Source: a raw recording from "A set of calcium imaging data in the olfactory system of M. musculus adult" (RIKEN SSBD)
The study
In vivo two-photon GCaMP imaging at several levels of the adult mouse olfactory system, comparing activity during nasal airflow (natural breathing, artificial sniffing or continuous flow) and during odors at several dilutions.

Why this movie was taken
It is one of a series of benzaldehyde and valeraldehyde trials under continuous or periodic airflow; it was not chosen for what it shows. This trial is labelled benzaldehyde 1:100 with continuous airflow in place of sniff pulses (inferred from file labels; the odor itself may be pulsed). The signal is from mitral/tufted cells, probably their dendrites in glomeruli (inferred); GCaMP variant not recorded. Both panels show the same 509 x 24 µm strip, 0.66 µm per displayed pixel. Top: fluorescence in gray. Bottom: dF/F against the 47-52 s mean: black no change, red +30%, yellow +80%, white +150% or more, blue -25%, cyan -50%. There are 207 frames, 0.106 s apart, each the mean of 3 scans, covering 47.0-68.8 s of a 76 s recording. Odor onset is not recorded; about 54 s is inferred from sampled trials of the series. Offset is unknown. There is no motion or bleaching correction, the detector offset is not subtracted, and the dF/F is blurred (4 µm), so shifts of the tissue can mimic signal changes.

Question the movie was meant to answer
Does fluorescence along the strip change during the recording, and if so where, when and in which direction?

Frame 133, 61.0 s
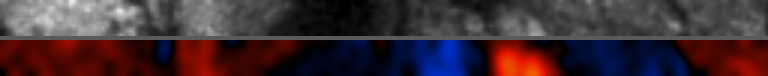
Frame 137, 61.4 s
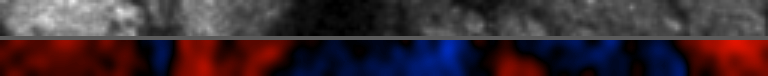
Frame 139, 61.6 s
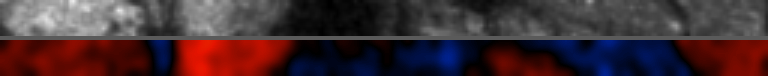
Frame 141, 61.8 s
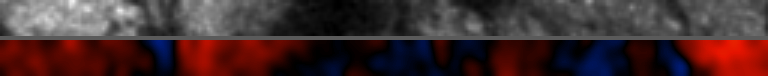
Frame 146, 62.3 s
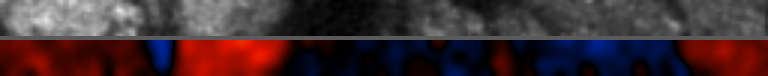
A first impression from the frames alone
Slow second rise after the odor pulses end. Frames: after falling to about +10% near 61.0 s, the territory rises over about five seconds to +36-38% by 66.2-66.6 s and is near that level at 68.8 s, with no 0.6 s cycle, while most other territories stay near baseline. The notes report the same rise in a repeat benzaldehyde trial but a fall below rest after valeraldehyde. Calcium left over from the pulses cannot increase like this. Established: odor-specific glomerular activity can outlast an odor. Inference: growing after-firing, release from inhibition, or benzaldehyde desorbing slowly from mucosa or tubing onto a sensitive receptor. It might act as a trace of the recent odor.

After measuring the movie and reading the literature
Smell unit brightens again after benzaldehyde stops
After pulses of benzaldehyde end, one odor-driven patch of the mouse olfactory bulb dims close to rest and then slowly brightens again until the recording excerpt ends about eight seconds later, in four of four benzaldehyde trials; after valeraldehyde it dropped below rest instead and only recovered to about rest or slightly above.

Four of four benzaldehyde trials show it: after the last pulse at about 60.5 s, the broad territory before the dark gap, probably the mitral/tufted dendrites of one glomerulus, falls near rest and then climbs until the excerpt ends. In the named movie it goes from +10% at 61 s to +36-38%. Slopes are 1.8 to 3.3 %/s, against about zero before odor. The others end near +36% with continuous airflow and +23 and +21% with periodic airflow.

Tests that the cause needs are missing: no air-only trial, no sensory-axon imaging, no odor measurement, no valeraldehyde under periodic airflow. So the ramp is seen and its mechanism is not.

I take the ramp as a calcium change. Averaging three scans, the 4 µm blur and the excerpt cannot create it, and the unblurred gray panel shows it. Shifts stay below a micrometre and do not grow. Fine structure changes slightly in one step at the odor but does not drift with the ramp in the left field. A small axial shift is not fully excluded. The late map matches resting brightness nearly as well as the odor response, so it does not by itself separate activity from gain; the opposite behavior of neighbouring territories does.

The first reader's picture needs narrowing. A smaller territory also climbs, a narrow bar beside the first is suppressed, and the last territory decays. After valeraldehyde the territory falls to about -15% and then recovers, past rest clearly in only one of two trials. The rise well above rest is thus seen only with benzaldehyde here.

Under periodic airflow the mean rises about 20% but the sniff-locked part does not grow: 7-11% in post-odor blocks, 11-13% before odor. Another territory in the same frames nearly doubles its sniff response, so growth would have been visible. The ramp is therefore not sniff-driven. This counts only weakly against lingering odor, because sniff locking fell in most of the strip, and odor held in mucus could drive receptors steadily.

I favor a slow circuit after-response, suppression lifting and tonic activity building (about 50%), over lingering odor (28%). The nearest paper opened, PMC13066794, reports slow, odor-specific post-odor activity in mouse glomeruli, inverted at population level. What remains new is a second rise in a glomerulus the odor itself excited: one main territory, presumably one mouse. The source paper could not be read and may plot it. The unseen last 7 s, and sensory-axon recordings if they exist, are the cheapest next tests. A role as an odor trace is untested.

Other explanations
1. Benzaldehyde lingering on mucosa or tubing, perhaps with receptors recovering from adaptation: about 28%. For: A rises above rest clearly only after benzaldehyde; two territories that the odor drives are the ones that rise. Against: sniff-locked amplitude of A rose during odor (to about 17-21%) but not in the ramp. Weak, because sniff locking fell in most of the field and odor held in mucus could act steadily; D's mean also rose during odor with reduced sniff locking.
2. Intrinsic after-firing or a self-sustaining network state: about 12%. For: C stays near +35% after valeraldehyde. Against: a near-return to rest precedes the ramp.
3. Shift of the tissue or focal plane: about 6%. For: small one-step change in fine structure after odor, fading bar. Against: the step comes with the odor and does not track the ramp in the left field; shifts do not grow; territories change in opposite directions.
4. Spontaneous drift: about 3%. Against: no comparable excursion in the 7 s before odor in 6 of 6 trials, same timing in 4/4.
5. Leftover calcium from the pulses: about 1%. It can only decay.

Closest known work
Nearest opened: PMC13066794. Mitral/tufted dendrites in mouse glomeruli, GCaMP6f, 5 s odors: post-odor activity is odor-specific, lasts many seconds and at population level is inverted relative to the odor response; rebound excitation is described for glomeruli suppressed during odor. Same: level, slow odor-specific after-activity. Left as new: here a glomerulus strongly excited by the odor rises again; that is one territory (plus D), and a population-level inversion does not forbid single exceptions.
- PMC3761593, Patterson 2013 (tried, not in the open collection): odor afterimage in mouse bulb, known here only from title and citations.
- PMC4219419 (opened): occasional mitral-cell off-responses, none in almost 1000 tufted cell-odor pairs; cell bodies, and no second slow rise in the passages read.
- PMC3578271 (opened): transient off-responses in juxtaglomerular cells; other cell type and speed.
- PMC5960692 (opened): odor-specific post-stimulus calcium in fly olfactory neurons; other species.
- PMC3027679 (abstract only): nasal flow reshapes rat bulb responses; no after-response in the abstract.

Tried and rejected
- In-plane motion as cause: no ramp-like shift.
- Focus change: sharpness and fine structure tested; a small step at the odor, no field-wide ramp. Axial shift not fully excluded.
- Gain or laser drift: territories move in opposite directions.
- Display processing: 3-scan averaging, 4 µm blur and the excerpt cannot make a several-second ramp in a 55 µm area; the unblurred gray panel shows it too. The excerpt does hide the ramp's end.
- Sniff-locked growth: absent in A and D, present in C.
- My earlier use of reduced sniff locking as specific to A and D: dropped, since most territories lose it.
- My earlier claim that a late rise follows both odors: narrowed, since trial 21 only returns to about rest.
- Carry-over: A/L at rest 0.528 in trial 17 and 0.526 in 18, but A/spots 0.646 and 0.692; undecided, as trial order and spacing are unknown.

